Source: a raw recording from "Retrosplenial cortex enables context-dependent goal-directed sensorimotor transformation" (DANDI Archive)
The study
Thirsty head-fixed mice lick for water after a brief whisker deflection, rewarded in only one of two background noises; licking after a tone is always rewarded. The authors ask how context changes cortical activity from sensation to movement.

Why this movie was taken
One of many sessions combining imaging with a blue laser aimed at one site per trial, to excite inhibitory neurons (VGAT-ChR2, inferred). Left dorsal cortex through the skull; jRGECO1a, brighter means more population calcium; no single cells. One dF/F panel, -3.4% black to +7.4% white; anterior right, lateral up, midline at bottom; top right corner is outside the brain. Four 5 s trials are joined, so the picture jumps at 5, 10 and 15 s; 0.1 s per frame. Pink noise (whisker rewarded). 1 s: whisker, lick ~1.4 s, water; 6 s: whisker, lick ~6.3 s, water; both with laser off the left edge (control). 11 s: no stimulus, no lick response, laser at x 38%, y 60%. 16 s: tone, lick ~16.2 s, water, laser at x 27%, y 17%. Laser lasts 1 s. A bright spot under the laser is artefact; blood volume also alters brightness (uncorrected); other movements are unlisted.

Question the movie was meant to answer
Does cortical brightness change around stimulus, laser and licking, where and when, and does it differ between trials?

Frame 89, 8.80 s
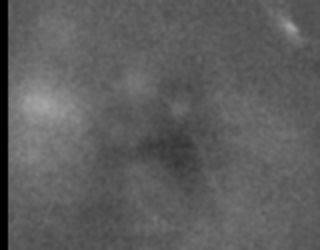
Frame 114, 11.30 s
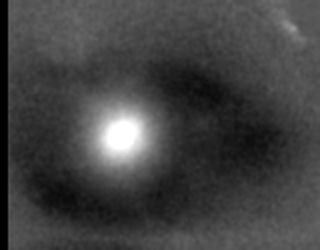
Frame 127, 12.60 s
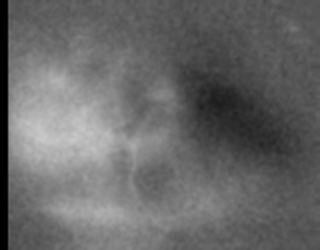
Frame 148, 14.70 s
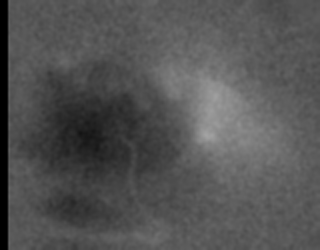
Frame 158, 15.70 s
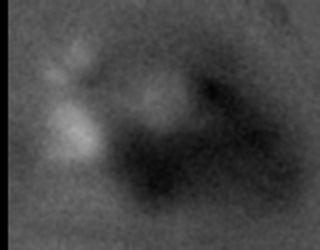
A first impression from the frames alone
Laser-period suppression changes shape: remote frontal and orofacial quiet comes early, then frontal cortex recovers while quiet concentrates around the beam with the laser still on. Seen: at 11.3 s the darkest areas are orofacial, anteromedial motor and posterior-medial cortex. By 11.9-12.0 s a deep, sharply bordered zone surrounds the beam while frontal cortex is closer to baseline. Established: exciting cortical inhibitory neurons silences beyond the light through lost excitatory input. Inference: the early remote quiet could be network disfacilitation, or a spontaneous trough, that the frontal network escapes, while sustained local inhibition deepens. A one-second inactivation would then not be one constant perturbation. The shrinking bright halo may exaggerate the late near-beam quiet.

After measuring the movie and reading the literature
Laser silencing dims cortex, then deepens nearby
In three of four laser trials without a sensory stimulus, in two mice, most of the imaged cortex dimmed within a fifth of a second of the light and briefly rebounded, and in two of them dimming then deepened beyond chance mostly within about 3 mm of the beam.

Tests that fail or are missing come first. In this trial frontal cortex does not clearly recover: pooled frontal signal is -1.3% early and -1.7% late, and only lateral spots lift at the end. A no-stimulus laser trial in which the mouse licked shows no onset dip, and its far cortex fell more than near cortex. No mouse with the indicator but no ChR2, and no light-only trial, was available.

What is seen: at laser onset the imaged cortex dims by about 2% in 0.2 s, partly rebounds in the next frame, and dims again. This happens in 3 of 4 no-stimulus laser trials, from two mice and three beam sites, and in neither of two tdTomato no-stimulus laser trials. Laser-free, 4 of 432 frames show a drop of 1% followed by a rebound of 0.5%. Then cortex 1.6-3 mm from the beam deepens from -1.0 to -2.5% while cortex beyond 4 mm changes by -0.15%. That near-minus-far change exceeds laser-free fluctuation in this trial (0.4% of windows) and in a second session of the same mouse (2.3%), but not in the other mouse (28%). So quiet deepens around the beam rather than moving there; the 'remote' orofacial and posterior areas are within 2.4 mm and stay dark. Frontal relief after the dip appears in the two other quiet trials, whose beams lie farther from frontal cortex.

Could processing have made it? The per-pixel percentile subtraction shifts each pixel's level, so absolute darkness is not comparable between places, but it cannot create change over time. Clipping hides the deepest late values, which understates deepening. Averaging five raw frames to 0.1 s blurs onset order and may hide a faster sequence. Choosing single trials could mislead: with four trials, chance remains a rival for the shape change. A fading halo is unlikely, because the change extends to 3 mm and can be larger off-centre. Blood is too slow for the 0.2 s offset, but a tdTomato trial drifts down by as much as the weakest quiet trial (-0.46 against -0.44). Slow indicator decay may also contribute to the gradual deepening.

Mechanism is untested: excited inhibitory cells and withdrawn recurrent excitation fit unit recordings in VGAT-ChR2 mice (PMC6892606) and the source paper's widespread decreases, absent without ChR2. What remains possibly new is the dip, rebound and later near-beam deepening within one pulse. Averaging the archive's many laser catch trials at full rate would decide.

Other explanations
1. Spontaneous fluctuation: about 10% for the onset dip, which is rare but was tested on only four trials from three sessions; about 25% for the shape change, since one of three quiet trials is within the null and the null windows overlap.
2. Slow indicator decay making constant silencing look progressive: about 35% as contributor to near-beam deepening; it does not give the 0.2 s rebound. Not testable here.
3. Fading light halo: about 10% as main cause. Late-minus-early change is flat out to 3 mm in this trial, and larger at 2.0-2.4 mm (-1.38) than at centre (-0.64) in rec_16214099 trial 2. A jRGECO1a-only subtraction could not be run; the paper's caption reports local photoactivation without widespread inhibition in such mice.
4. Blood or motion: about 5% for the dip, slow minor contribution to deepening possible. Near ring recovers -3.22 -> +0.19 in 0.2 s at offset. However one tdTomato laser trial also shows a near-beam decline of -0.46 (far -0.16), as large as the weakest quiet trial's -0.44, so that trial is not evidence by itself.
5. Light seen by the mouse, startle or facial movement giving dip or rebound: about 20% (30% for the rebound alone). Movements are unlisted; every control-site trial has a stimulus, so a light-only test could not be run.

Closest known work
Nearest: PMC6892606 (Li et al., eLife 2019; passages opened). Same: VGAT-ChR2 inhibition spreads >1 mm beyond the light through cortical coupling, 10 ms lag at 2 mm, rebound after offset. Different: units, about 2.5 mm range. Left as possibly new: a cortex-wide dip with a 0.2 s rebound during the light (3 of 4 trials) and later near-beam deepening (2 of 4).
PMC13313688 (source; passages opened): widespread decrease in the same preparation; changing profile not found.
PMC8795561 (PNAS 2022; passages opened): S1 silencing lowers fMRI in connected areas over 20 s; no fast dynamics.
PMC8457825 (eLife 2021; passages opened): heterogeneous off-target effects at about 0.3 mm in monkey V1.

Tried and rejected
My first count ('2 of 2 replicates') left out the no-stimulus trial with a lick, which lacks the dip; it is now counted. Mean distance of negative signal from the beam barely changed (2.6 -> 2.5 mm) in the main trial, which does not favour contraction, though clipping weakens it; it fell and then rose in rec_16214099 trial 2 (3.49 -> 2.87 -> 3.44). Stimulus trials do not consistently show near-only deepening. Not runnable: jRGECO1a-only control, light-only control-site trials, unclipped values, haemodynamic correction, movement traces, averaging many catch trials. Three searches on sustained inhibition dynamics gave nothing closer.

